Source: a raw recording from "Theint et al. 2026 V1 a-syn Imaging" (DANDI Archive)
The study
The authors inject primary visual cortex (V1) of Thy1-jRGECO1a mice with alpha-synuclein pre-formed fibrils, which seed aggregates like those in Lewy body dementias, or with a control solution, and image neurons through a cranial window over the following months, with and without visual stimuli.

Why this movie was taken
It is one of many recordings of spontaneous and visually evoked activity, and was not chosen for what it shows. The mouse is awake and head-fixed before a black screen, 3 months after injection; the file does not say which injection it got. Upper layers of V1 are imaged. jRGECO1a, a red calcium indicator, brightens in neurons and their processes when they fire; it does not report aggregates. Left: fluorescence. Right: rise above each pixel's 30th percentile in this clip (0 to +99%), same field; faint flickering grain is photon noise. The clip is 59.6 s from the middle of a longer recording, 0.4 s a frame (4 raw frames at 10 Hz averaged), so fast events are blurred. Pixels are 1.1 µm. Frames were rigidly aligned; motion in depth remains and bleaching is uncorrected. The picture may be rotated or mirrored.

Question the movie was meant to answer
Without a visual stimulus, which neurons in this field change their calcium signal, when, how often, and do they do so together or separately?

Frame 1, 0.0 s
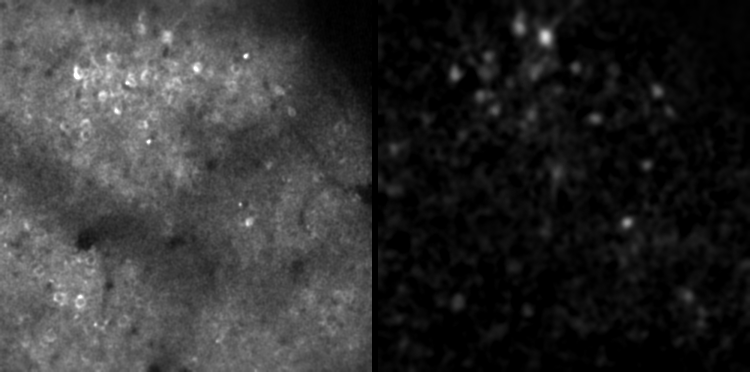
Pyramidal neurons in the upper layers of mouse visual cortex fill this field, embedded in a felt of dendrites and axons. Many cell bodies appear as rings, because jRGECO1a fills the cytoplasm and largely stays out of the nucleus, while the dark bands and pits are probably blood vessels and their shadows. When a neuron spikes, voltage-gated channels admit calcium, the indicator binds it and brightens within tens of milliseconds, then dims as pumps and buffers clear the calcium; its half-decay was 110–180 ms in Thy1-jRGECO1a mice shown gratings (PMC6181368). With only a black screen in view, firing should come mainly from recurrent cortical input, thalamic drive and the animal's arousal or movement. The clip asks which cells join in, and whether they do so together. Seeded alpha-synuclein could alter that activity, but this mouse's injection is unknown.

At the start the network is mostly quiet, with a sparse subset above its own baseline. One neuron in the densely labelled patch is strongly elevated, several neighbours are weakly so, and a lone cell across the darker band is moderately raised. A faint tapering streak below the patch may be a dendrite. Steady brightness is no guide to firing: many bright rings show little rise. One frame cannot separate rising calcium from the tail of earlier spikes.

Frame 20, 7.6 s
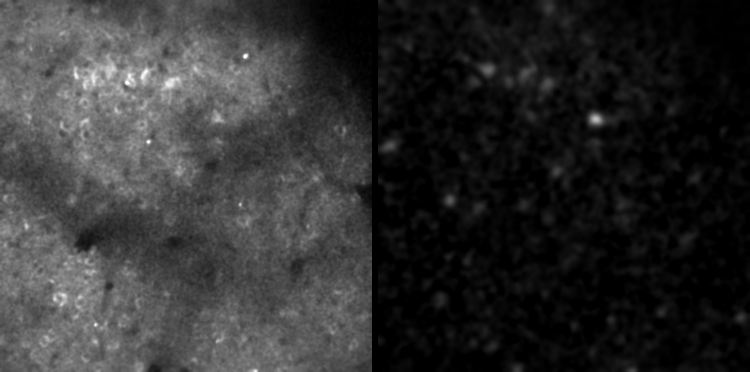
The network is firing sparsely, with activity passing between scattered neurons, while its neuropil also rises and falls as one. The neuron that led at 0.0 s has returned near baseline by 1.2 s, a short transient as calcium is cleared. By then two cells, one inside the dark band and one right beside the lone cell noted earlier, are strongly raised; the second peaked first, at 0.8 s, and a single pairing could be chance. A neuron at the field edge beside the patch saturates at 1.6–2.0 s.

The neuropil then falls by about 14% across the field to 3.2 s, almost every cell goes quiet, and it rebounds within 0.4 s. Inactive rings and compact bright spots keep their contrast, so this is probably a lull in shared input rather than depth motion. In other mouse V1 recordings, neuropil activity is coherent over at least 200 µm (PMC5519560).

Single cells keep their own courses. The dark-band neuron is low at 2.4 s and raised again from 4.0 to 5.2 s, so it fired at least twice. A ringed neuron near the far vessel peaks at 2.0 s, is at baseline by 2.8 s and rises again at 3.6–4.0 s. A cell only faint at 0.0 s climbs at 6.4 s, dips, and now leads the field.

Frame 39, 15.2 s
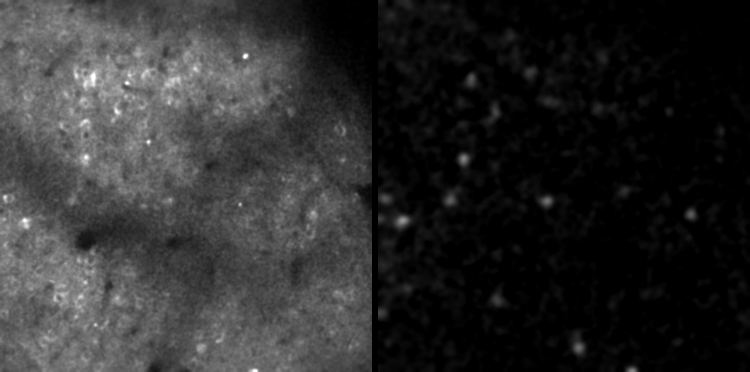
The network gathers into a brief, broad episode at 8.4 s and then falls silent. A long, thin process beside the patch, with about 130 µm of it in the plane, lights up at 8.0 s. At 8.4 s several patch neurons and one near the far vessel are strongly raised over lifted neuropil; by 8.8 s they are fading and the process is gone. Inactive rings and compact spots keep their contrast, so calcium in an axon or dendrite is likelier than a focal shift. By 9.2–9.6 s the neuropil is about 12% low and almost no cell stands out, which suggests a shared lull in input.

By 10.0 s activity includes neurons across the dark band, beside the vessel-like pit; one leaves a weak tail at 11.2 s. A patch neuron that saturated at 8.4 s does so again at 11.6 s, and almost everything is low at 12.8 s except one distant cell.

At 14.0 s one ringed neuron fires strongly, about a cell's width from the 7.6 s leader and so probably its neighbour, and by 15.2 s it has dimmed. A branched process lights up elsewhere in the patch, perhaps calcium in a dendrite. The neuron near the far vessel fires again at 13.6–14.0 s after a return to baseline. Now a scattered, mostly different set is moderately active.

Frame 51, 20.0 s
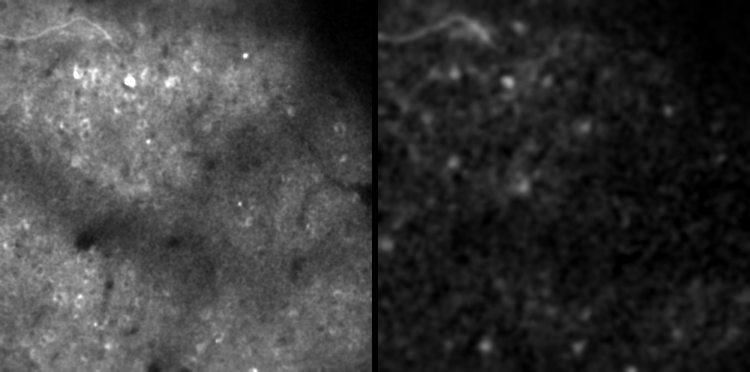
The network passes activity among small, changing sets, and then a lull at 18.8–19.2 s gives way to a surge in shared input. The long process seen at 8.0–8.4 s returns faintly at 16.8 s and brightly at 19.6–20.0 s, along the same path each time. At 19.6–20.0 s it brightens as the neuropil climbs, while inactive rings and compact spots keep their contrast. Calcium in one recruited axon or dendrite is therefore likelier than a depth shift. One patch neuron is raised at 16.8 s and again at 19.6 s, when the process is also bright, but a different neighbour leads at 20.0 s, so nothing ties either cell body to the process. Arousal could drive such a surge, but it was not recorded.

Other cells fire on their own schedules. Scattered ringed neurons rise at 15.6–16.0 s; one in the sparser tissue fades slowly through 18.4 s, suggesting repeated spikes. At 17.6 s a neuron near the far vessel fires strongly and almost alone, then dims. An adjacent pair at the patch edge rises together at 18.4 s, just before the lull.

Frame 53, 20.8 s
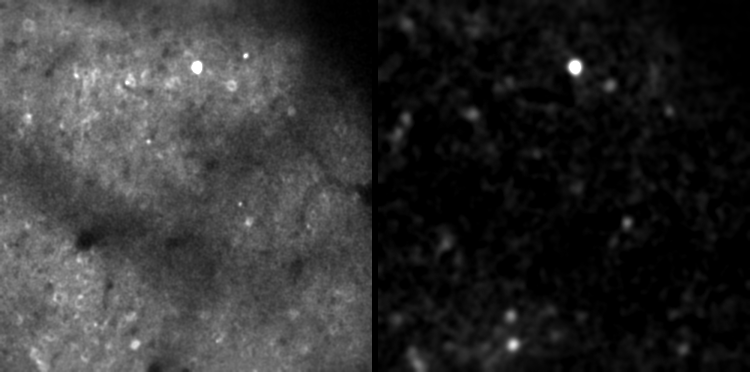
One neuron in the dense patch fires hard, probably in a burst: its cell body is near its own baseline at 20.0 s, among the brightest objects in the field at 20.4 s and just as bright at 20.8 s. Indicator half-decay is 110–180 ms in Thy1-jRGECO1a mice (PMC6181368), so this plateau needs continued spiking rather than slow clearance. Its body looks solid rather than ringed, partly because its signal saturates the display; it is almost uniform at rest too, so the plane probably grazes the cytoplasm beside its nucleus.

The surge around it is ending. The long process is gone by 20.4 s and the 20.0 s leader fades by 20.8 s, as expected when calcium is cleared, while inactive rings keep their contrast. The burst therefore reflects firing and not a change of focus.

Other cells join on different schedules. A neuron across the dark band is raised by 20.4 s; farther beyond the band one cell climbs from near baseline to strong by 20.8 s beside a moderately raised neighbour. The overlap could reflect shared arousal, or chance.

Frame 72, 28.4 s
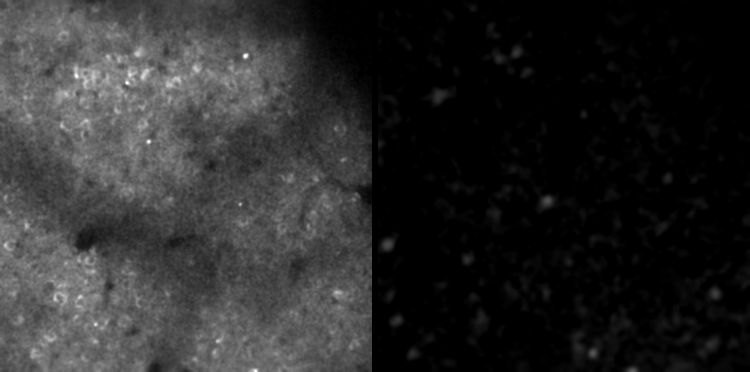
The network runs through a busier few seconds and then goes unusually quiet. The burst neuron stays saturated through 22.8 s, is about half dimmed at 23.2 s and near baseline by 24.8 s, so its plateau of more than 2 s reflects sustained spiking. A ringed neighbour is strong from 21.6 to 22.4 s and falls by 23.2 s, overlapping the burst but following its own course.

At 23.2–23.6 s a tight group in the dense patch lights up along with a thin process leading to it. Many familiar rings stay distinct, so calcium in a dendrite, perhaps from back-propagating spikes, is plausible. This process follows a different path from the one seen at 20.0 s. Two members of the group brighten again at 24.4 s; one remains raised at 24.8 s as another neighbour joins.

A distant neuron peaks almost alone at 26.0 s and is still saturated when a brief neuropil lift at 26.4 s brings in others. By 27.2 s nearly every cell is low and the neuropil is about 13% below its usual level. Compact bright spots do not dim with it, so a shared lull in input is likelier than a depth or brightness change. Weak, scattered signals return from 28.0 s.

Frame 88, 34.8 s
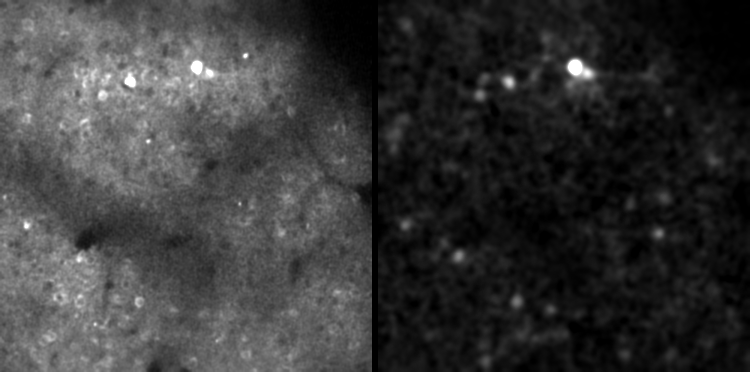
The network passes through further lulls, and then activity returns most strongly in one patch neuron. A neuron across the dark band fires at 29.2–30.0 s while an adjacent pair in the dense patch rises weakly; it dims at 30.4 s, brightens again at 30.8 s, and nearly every cell is low at 31.6 s and again at 32.4 s. At 32.8 s several patch neurons rise at once over a modest lift in the nearby neuropil, which suggests shared input. A lower-patch neuron is strong at 33.2 s, and by 33.6 s a mostly different, scattered set is active.

At 34.8 s the neuron that burst at 20.4 s saturates the display again, with a bright neighbour and a faint process trailing past it. Its site was weakly to moderately raised at 32.8–33.2 s, near baseline at 34.0 s and climbing at 34.4 s, as expected of real firing. Other patch cells brighten over lifted neuropil. Nearly all inactive rings keep their contrast in the patch and across the band, so a depth shift is not needed to explain the jump. Arousal could contribute to the surge, but it was not recorded.

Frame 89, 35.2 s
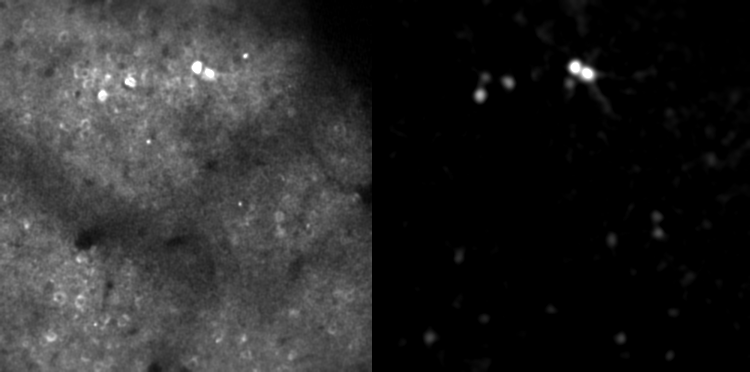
Two touching neurons in the dense patch now fire strongly together. The leader from 34.8 s stays saturated, while its neighbour climbs from clearly raised to saturated within 0.4 s, so its calcium is rising later or more slowly. A thin process slants away from the pair, with fainter ones around it, probably dendrites filling with calcium as spikes back-propagate.

Elsewhere in the patch, a small cluster changes unevenly: one cell brightens markedly, a filled one beside it dims and a third stays weak. The neuropil falls by about 12% across the field as these cells stay bright, so a general brightening cannot explain them. Inactive rings and compact spots keep nearly their usual contrast, so the cells that fade or appear across the dark band are probably ending or starting responses of their own. The leader's persistence through the fall strengthens the case for real firing at 34.8 s. Shared local input could drive the pair, but some of each cell's signal may spill into the other.

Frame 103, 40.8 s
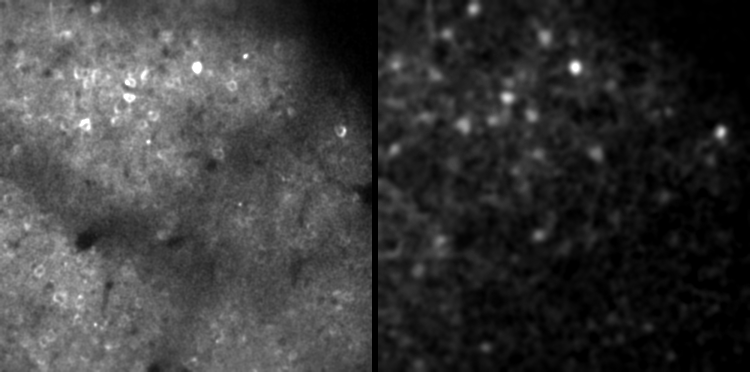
The network swings between lulls and short, broad episodes, and the touching pair separates. Both cells fall steeply by 36.0 s, as do their processes and the nearby cluster, as calcium is cleared. After a lull to 36.4 s, a broad episode at 36.8 s raises the 35.2 s leader, two neurons across the dark band and several others at once; those two are already fading at 37.2 s and low by 38.0 s. The leader fades, then saturates at 40.8 s with its neighbour near baseline. So these are two neurons with partly independent firing, and spillover cannot explain the leader's signal.

After near-silence at 39.2 s, three adjacent patch cells and a distant neuron near the field edge rise together at 40.0 s. The neuropil drops to about 10% below its usual level at 40.4 s while the edge neuron stays bright, then rebounds within 0.4 s. By 40.8 s one of the three patch cells is weak, another has climbed and more neighbours have joined, over neuropil lifted most strongly around the patch. Inactive rings and compact spots barely change through this swing, so shared input, perhaps with arousal, is likelier than depth motion.

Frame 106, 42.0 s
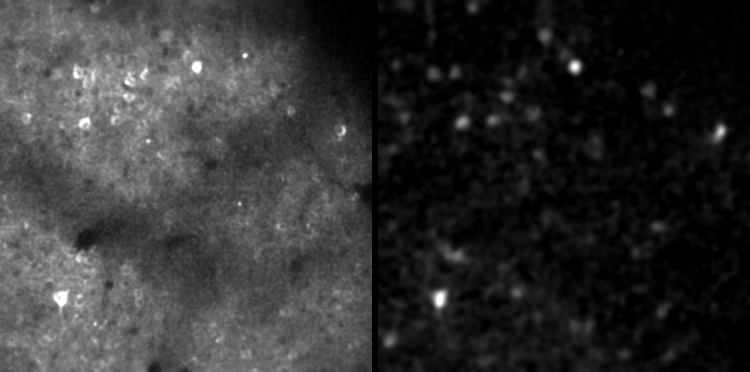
The broad episode breaks up and leaves a few neurons firing on their own schedules. The leader from 40.8 s stays at or near saturation throughout, and the neuron near the field edge stays strongly raised; sustained spiking probably keeps calcium entering both. Another patch neuron climbs to saturation by 41.2 s while a cell near the leader also brightens. Both hold through 41.6 s, then drop steeply by 42.0 s as calcium is cleared. The surrounding neuropil is already falling at 41.6 s, so these cells outlast the shared lift.

At 42.0 s a neuron across the dark band goes from near baseline to saturated within 0.4 s, after the shared lift has subsided. Its body is angular with a process extending from it, probably a pyramidal cell with calcium filling a dendrite during a burst. A ring was visible at this site earlier, and the site was raised at 1.6 and 4.0–4.4 s, so this is probably the same neuron firing again. Inactive rings keep their contrast on both sides of the band, so the jump reflects firing.

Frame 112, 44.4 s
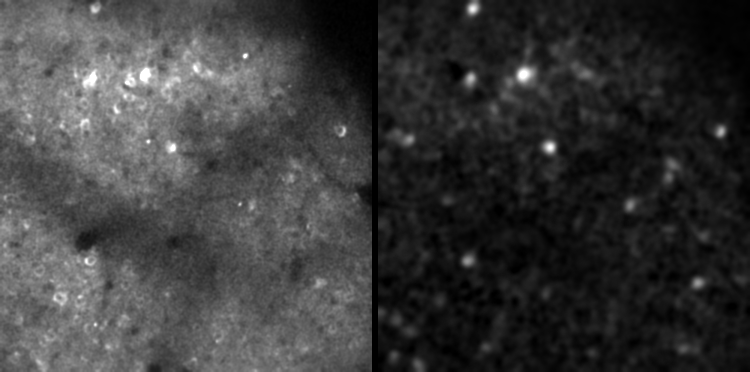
The neurons that led at 42.0 s fall quiet on separate schedules, and a different set takes over. The patch leader drops to moderate by 42.4 s. The angular neuron across the dark band stays strong through 42.8 s, fades by 43.2 s and is a plain ring near baseline at 43.6 s; about 0.8 s of sustained signal, then decay, supports a real burst. A second patch neuron peaks at 42.4 s, and one near the field edge beside the patch peaks at 42.8 s.

At 43.6 s nearly all cells are low and the neuropil dips, a brief lull in input. The edge neuron falls over 0.8 s to near baseline and is strong again 0.4 s later. With an indicator half-decay of 110–180 ms in these mice (PMC6181368), that is ordinary clearance followed by a second response.

Two adjacent patch cells then rise together at 44.0 s; by 44.4 s one saturates while the other eases, and a neuron at the patch margin jumps from near baseline. Neuropil lifts around the patch as inactive rings keep their contrast, suggesting shared input.

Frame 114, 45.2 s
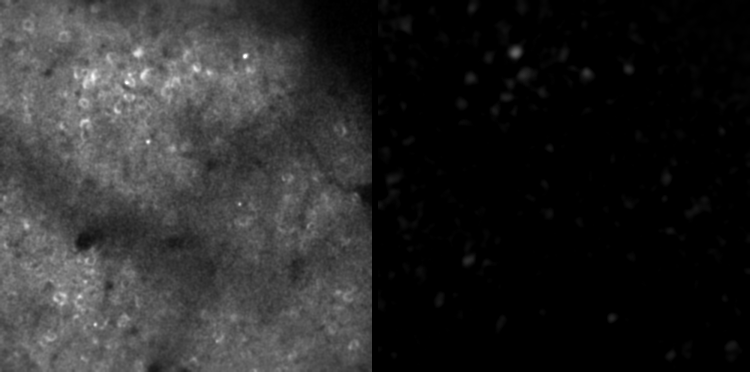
The network drops into another lull as its small groups hand over quickly. The saturated patch leader and the patch-margin neuron, both at their brightest at 44.4 s, dim to moderate by 44.8 s as calcium is cleared, and neither is more than weakly raised by 45.2 s. Two ringed patch cells, one just beyond the other, rise together at 44.8 s beside a neighbour that is still raised, while a neuron beyond the dark band also brightens. All of these fade within 0.4 s, so shared local input is possible but this is only one brief pairing.

At 45.2 s almost every cell and the neuropil are at or below baseline. The neuropil has fallen by about 15% since 44.4 s, while inactive rings and compact bright spots keep their contrast. A withdrawal of shared input therefore explains the lull better than a change of depth. One patch neuron brightens against the fall, so it is probably firing modestly on its own.

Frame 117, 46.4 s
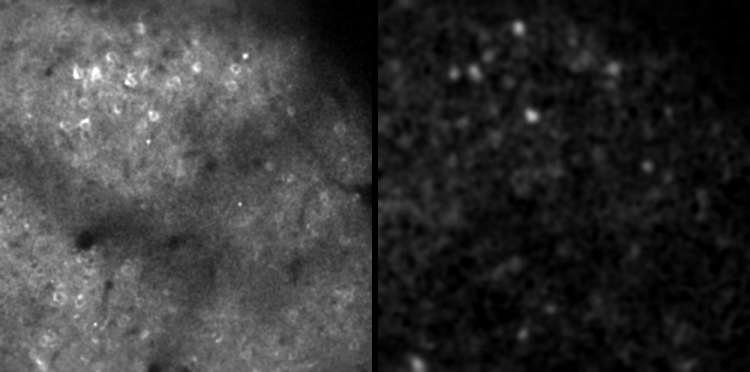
The network climbs out of its lull as neuropil signal rises step by step across the field, suggesting returning shared input. The patch neuron that brightened against the fall at 45.2 s rises further by 45.6 s, then dims by 46.0 s and is near baseline at 46.4 s. That brief rise and decay strengthens the case for real firing. A neuron in the dark band stays weakly raised from 45.6 to 46.0 s, then fades as others join.

By 46.4 s two adjacent patch neurons are raised together, one already weakly up at 46.0 s. A ringed neuron lower in the patch jumps from near baseline to lead, while cells at the patch's outer edge and the far field edge also brighten. Inactive rings in the patch are as distinct as before, so these onsets reflect firing, and shared drive, perhaps with arousal, is plausible. The new leader's ring, faint at 45.2 s, becomes easy to see because its cytoplasm fills with calcium.

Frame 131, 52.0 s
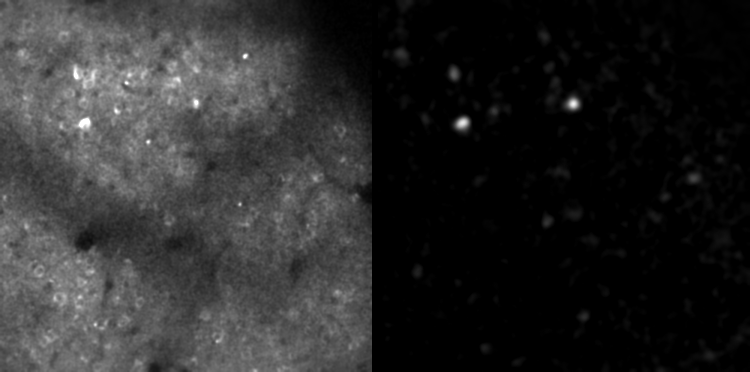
The network hands activity between small sets for several seconds without a field-wide lull, then narrows to two strongly active neurons in the dense patch. The lower-patch leader from 46.4 s is near baseline by 47.2 s, while the adjacent pair separates: one strengthens as the other dims, and both are weak by 48.4 s. At 47.6–48.0 s a neuron near the far vessel, one at the patch margin and one across the dark band fire strongly, each on its own schedule. By 48.4 s activity has moved mostly outside the patch. A single patch neuron is raised at 49.2 s, and another neuron near the far vessel is almost alone at 50.0 s.

At 51.2 s one patch neuron is saturated, alongside a distant cell that is gone by 52.0 s. The patch neuron stays saturated and a second, well separated one joins it, while neuropil falls by about 8% across the field. A general brightening cannot explain them, so sustained spiking is likely, though their overlap may be chance. Inactive rings keep their contrast, so the second neuron's rise is not a change of focus.

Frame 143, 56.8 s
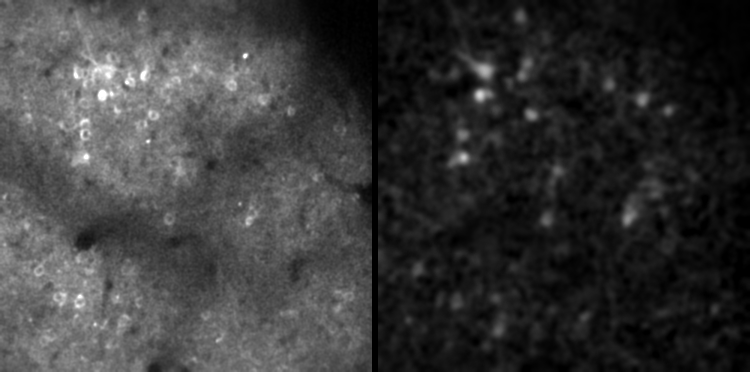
The network drops out of its two-neuron state, lulls again, then builds a broader episode centred on the dense patch. Both 52.0 s leaders are only weakly raised by 52.8 s as calcium clears, while a neuron near the far vessel fires strongly, dims at 53.2 s and is strong again at 53.6 s, so it probably fired in two bouts. At 53.2 s a separate group of patch neurons rises together, two of them nearly saturated, and fades within about 0.4 s. By 54.4 s only weak signals stand out in the patch, with neuropil low.

Neuropil lifts at 55.2 s as a cell at the patch's outer edge and another across the dark band lead. At 56.0 s one compact patch neuron fires strongly and is down by 56.8 s, while its neighbour climbs from moderate to lead and a lower-patch neuron joins. A branched cell strengthens with a short slanting process, perhaps dendritic calcium during spiking. Two cells in or beyond the dark band stay raised through 56.8 s. Inactive rings keep their contrast as neuropil lifts again at 56.8 s, so shared input is a better explanation than a depth shift.

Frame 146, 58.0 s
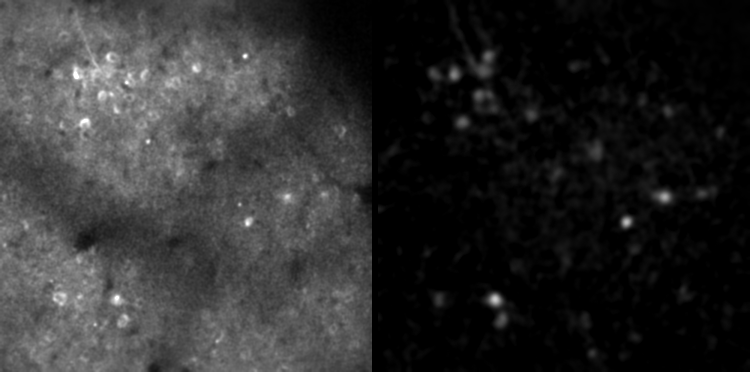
The network's broad episode collapses, and activity narrows to a few neurons mostly across the dark band. By 57.2 s the compact patch leader, the lower-patch neuron and the surrounding neuropil have dropped together; with a half-decay of 110–180 ms in these mice (PMC6181368), calcium clearance can do this within 0.4 s once input stops. One patch neuron instead fades slowly through 58.0 s, suggesting a few later spikes, while another toward the patch's outer side rises to 57.6 s and then dims.

One neuron across the dark band stays raised and strengthens to 58.0 s as neuropil falls, so sustained firing is likely. A second climbs from moderate to strong, and a third, beyond the vessel-like pit, goes from near baseline to strong within 0.4 s.

In the patch, a steeper and longer process lights up at 57.6–58.0 s after the branched cell and its short process have dimmed. It follows the path of the process seen at 23.2 s, so it is probably that same dendrite or axon active again rather than the short one growing or moving into focus.

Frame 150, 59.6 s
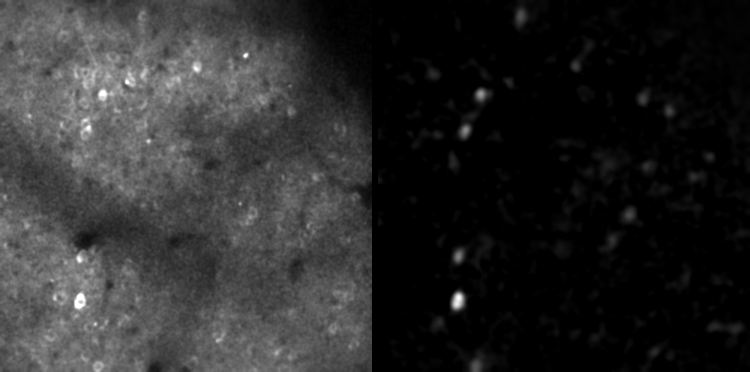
The network recruits one more short, broad episode, then leaves one neuron strongly active. At 58.4 s the patch neuron that burst at 20.4 s jumps from weak to saturated once more, then fades over about a second. At 58.8 s neuropil lifts and cells on both sides of the dark band join, with more neurons active than at any other moment of the clip, suggesting shared input. One saturates with a thin process above it, right beside a neuron already raised at 58.0 s; it fades through 59.6 s.

Beyond the vessel-like pit, the cell strong at 58.0 s decays while a ringed neuron nearby rises by 58.8 s and stays near saturation to the end. Neuropil drops at 59.2 s, so sustained spiking is likely there.

Over the minute, neurons mostly fired separately or in brief, changing groups, but their onsets clustered more than chance predicts and came mainly when neuropil was high. Inactive rings and the brightest compact spots held their contrast throughout, so depth motion played little part. Without a movement record, arousal remains a guess, and nothing here identifies an effect of alpha-synuclein.

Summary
Pyramidal neurons in upper V1 fire spontaneously, probably on recurrent and thalamic input, and jRGECO1a brightens as spikes let calcium in, then dims as calcium is cleared. The network worked mainly through small, changing sets of cells, set on neuropil that rose and fell together across the field. Scattered transients from 0.0 s led to a broad episode at 8.4 s and silence at 9.2–9.6 s. One patch neuron burst from 20.4 to 22.8 s. After lulls at 27.2 and 31.6 s, two touching neurons saturated together at 35.2 s and later separated. Broader episodes came at 36.8 and 40.8 s; an angular neuron across the band fired at 42.0–42.8 s. Another lull at 45.2 s was followed by gradual recruitment, two strong patch cells at 52.0 s, and broader episodes near 56.0 and 58.8 s. A neuron beyond the vessel-like pit stayed bright to 59.6 s. Cell rings that were not firing kept their contrast within about 8%, so depth motion explains little of this.

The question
The movie largely answers this. About 90 sites brightened clearly; the typical one did so about three times in the minute, the busiest nine, and half of the events lasted 0.8 s or less. Most sites fired separately or in brief groups whose membership turned over. They were not fully independent: onsets clustered more than randomly shifted copies of the same records, and were about three times as frequent when neuropil was in its highest third as in its lowest. At 58.8 s, 13 sites were active at once; at 27.2 and 39.2 s none was. Counts are approximate, because 0.4 s averaging merges spikes and sites were chosen for having brightened. Shared lifts suggest common input, but without a movement record its source is unknown.

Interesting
1. One patch neuron bursts repeatedly: the same site is strong at 20.4–22.8, 34.8–35.2, 36.8–37.2, 40.8–42.0 and 58.4 s, and often quiet between. It could be unusually excitable or strongly driven. I am confident it is one cell, less so about the cause. Longer recordings, then targeted patch recording, would test this.

2. Several small, compact spots stay bright throughout with almost no rise, and do not follow the neuropil. jRGECO1a is known to collect in lysosomes as bright, poorly responsive spots (PMC4846379), also in these mouse lines (PMC6181368), so that is the leading guess; lipofuscin or dying cells remain possible. Spectral imaging, then LAMP1 and phosphorylated alpha-synuclein staining of the same tissue, would help.

3. Broad lifts alternate irregularly with near-silence, with neuropil more than 8% low at 2.8–3.2, 9.2–9.6, 12.8, 18.8, 25.6, 27.2–27.6, 36.0–36.4, 39.2 and 40.4 s. The compact spots do not dim then, so these are probably real lulls in input. Field brightness swings by a similar amount in another recording of this mouse and in one of another mouse, so the size of the swings is not special to this clip. Arousal could drive them; pupil and running records would tell.

4. Single processes light up repeatedly along a fixed path: one of about 130 µm at 8.0–8.4, 16.8, 19.6–20.0 and 33.2 s, another at 22.8–24.0 and 57.6–58.0 s. They are probably individual axons or dendrites carrying calcium; tracing them in depth would show whose they are.

